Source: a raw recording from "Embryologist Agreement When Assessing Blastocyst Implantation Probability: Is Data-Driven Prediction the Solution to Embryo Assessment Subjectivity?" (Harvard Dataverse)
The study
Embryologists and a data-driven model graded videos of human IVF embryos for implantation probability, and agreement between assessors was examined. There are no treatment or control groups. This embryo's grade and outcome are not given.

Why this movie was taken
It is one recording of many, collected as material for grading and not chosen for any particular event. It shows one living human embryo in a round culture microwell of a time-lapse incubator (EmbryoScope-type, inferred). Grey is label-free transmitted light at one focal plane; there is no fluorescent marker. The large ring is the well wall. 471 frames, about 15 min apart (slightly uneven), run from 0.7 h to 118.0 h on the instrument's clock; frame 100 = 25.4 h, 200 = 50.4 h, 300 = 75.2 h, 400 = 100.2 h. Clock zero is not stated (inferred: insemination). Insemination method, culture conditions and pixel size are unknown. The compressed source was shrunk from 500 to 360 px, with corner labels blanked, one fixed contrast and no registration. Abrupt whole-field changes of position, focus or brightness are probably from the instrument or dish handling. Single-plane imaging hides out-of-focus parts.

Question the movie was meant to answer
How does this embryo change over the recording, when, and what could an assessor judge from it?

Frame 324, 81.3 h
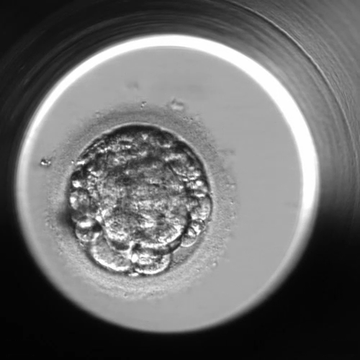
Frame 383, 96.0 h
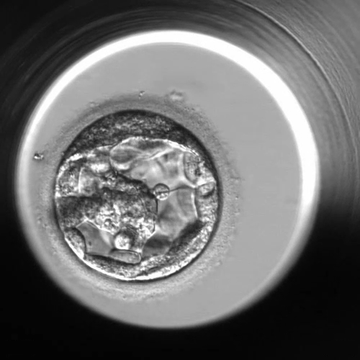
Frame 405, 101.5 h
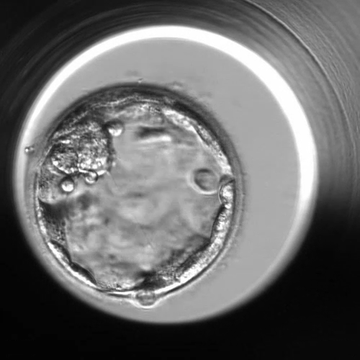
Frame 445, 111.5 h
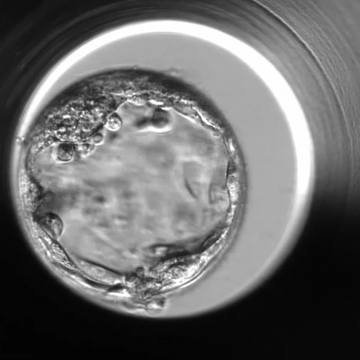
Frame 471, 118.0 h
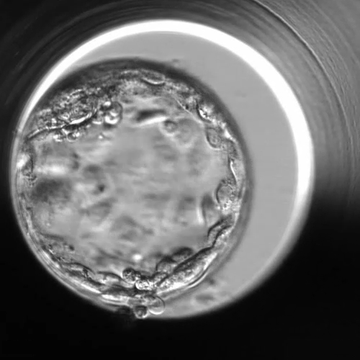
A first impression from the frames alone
The blastocyst later exceeds the size at which it collapsed without collapsing again. Seen: shrinkage at 102.0 h and a deep collapse at 105.8 h occur below the diameter reached at 111.5-118.0 h, when no further collapse is recorded. A fixed stretch threshold therefore does not fit. Outside bodies enlarge one frame before the first shrinkage, and granular cells crowd the inner side of the breach by 111.5 h. Known: in mouse, pressure strengthens trophectoderm junctions. Inference: the breach acted as a leaky valve later plugged by cells, or junctions were reinforced after failure.

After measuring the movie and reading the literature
Collapsed human blastocyst later grew past collapse size
In two human embryos, four of five sudden shrinkages were followed by growth beyond the size at which the shrinkage began, but in only one of those four cases did no further large shrinkage follow before the recording ended, and one of the two embryos did this with no visible breach.

What cannot be tested comes first: these images show no junctions, pressure or leak site, and the record stops at 118 h. Plugging, reinforcement and resealing are therefore inferences.

What is seen is a matter of size. The main embryo shrinks in one frame at 406-407 (tracked radius 103.9 to 97.4 px, noise 0.3-0.5 px), refills to 107.4 by frame 416, deflates slowly, and collapses at 422 with trophectoderm pulled off the zona. It passes both earlier sizes by frame 433 and ends near 120 px. The tracker leans high after 422, but outer edges on upper-right rays rise 7-11%, and the opposite lower-left edge also moves outward, so neither drift nor a shift of the embryo produces the excess. 'No further collapse' holds for large events only: growth dips at 435-441 and 451-457 and is almost flat after 451, when the embryo also reaches the well edge in projection.

Counting across embryos narrows the claim. In two embryos, 4 of 5 drops were later outgrown: 2 of 2 here, 2 of 3 in EQWJ_737. The second EQWJ excess is only 3-5%, read by hand. But 3 of those 4 outgrowths ended in another loss. The full finding, outgrowth without another large collapse, is 1 of 4, and 0 of 3 other movies show it. One size threshold per embryo does not fit; a tension threshold remains possible, because wall and zona thickness change.

The plug is not needed. EQWJ shows no visible breach when it outgrows its losses, though one plane could hide one. In the main movie the first loss size was outgrown at 413-416, before cells visibly crowd the breach, by 436. LIDI_1272 carries outside bodies with no large collapse in 16 sampled frames. New or enlarging outside bodies do accompany 3 of 3 main growth stops here, but that was noticed afterwards, and bodies also appear or change at 396-397, 443-444 and 450-451 without a stop.

The plainest account is transient leak, resealing and refilling. PMC11247853 states it; the nearest data are in PMC6334947, where expanded human blastocysts contract a mean of 2.0 times. The passages read do not compare loss size with later maximum, so that comparison in two recordings is all that is left as new. The dataset record does not mention collapse; the source paper could not be found. A blind count of extrusions, growth stops and sizes in all 143 recordings would decide whether a breach matters.

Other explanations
1) Breach as a leaky valve later plugged by cells, about 0.1 as a contributor. For: new or enlarging outside bodies accompany 3 of 3 main growth stops in the main movie (406, 417-418, 436), chosen after the fact; cells later pack the inner side. Against: the first body (396-397) came with no stop; bodies also change at 443-444 and 450-451 during growth; the first loss size was outgrown before visible crowding; LIDI has bodies without a seen collapse; EQWJ outgrows without a breach; the largest visible detachment at 422 is away from the breach, though the leak point itself is not seen. 2) Junction reinforcement, about 0.1: untested; 3 of 4 outgrowths ended in another loss, and EQWJ's later collapse was deeper. 3) One fixed size threshold, under 0.05: main losses began at tracked radii 103.9 and 107.4 (the second after deflation to 104.1), and later size was larger than both; EQWJ losses began at about 190, 270 and 281 px width. Tension was not measured, so a fixed tension threshold remains possible. 4) Contact with the well edge by about 451 could help flatten late growth; not excluded. 5) The record ends too soon; not excluded. 6) Drift or focus: rejected for the size excess, undecided for late 1-2 px dips.

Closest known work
Nearest opened: PMC6334947 (passages): thawed human blastocysts imaged every 5 min; 78.6% of expanded ones contract, mean 2.0 contractions; maximum and contraction areas recorded; more contractions where trophectoderm cells are sparse. Same: repeated contraction and re-expansion in one embryo. Differs: thawed embryos, and the passages read do not compare loss size with later maximum. PMC11247853 (opened): leakage relaxes tension, gaps close, the embryo re-expands, mostly within 3 h; same mechanism as preferred here; no plug in the passages read. PMC10546075 (opened): collapse in 37.0%, mechanism unclear; cites Esbert 2017 on assisted hatching and collapse frequency (not opened). PMC6993169 (opened): defines collapse (at least 50% volume loss) versus contraction. PMC10310642 (opened): cells expelled by blastocysts and left in the zona; not about collapse. PMC8933899, PMC11595650, PMC12985992 (not opened): expansion and zona thinning. The mouse pressure/junction work the first reader cited was not found. Left as new: only the within-embryo comparison of loss size and later size in these two recordings.

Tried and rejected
Outer-zona circle at low thresholds (8, 15) jumped because the early zona is faint. Dark-ridge tracing on 8 rays lost the boundary after 422; its late values, some of which fall below earlier ones, are tracking failures by overlay and were not used. The automatic circle in EQWJ caught the halo; widths were read by eye on a grid: about 190 px at 382, 268-272 at 432, 280-282 at 444, so the 3-5% second outgrowth is a small, hand-read difference. That fit also gave an absurd rise at 445 and was discarded there. Between 422 and 426 the circle follows the zona rather than the detached trophectoderm, so collapse depth was not measured and the 50% volume definition was not applied. LIDI was only sampled every 5-10 frames; a brief collapse there could have been missed. A blind count of outside-body changes against growth rate was not done. Single-plane imaging could hide a breach in EQWJ or an earlier plug in the main movie; image shrinking to 360 px and 15-min spacing could hide small or brief losses, but cannot produce the repeated size excess.

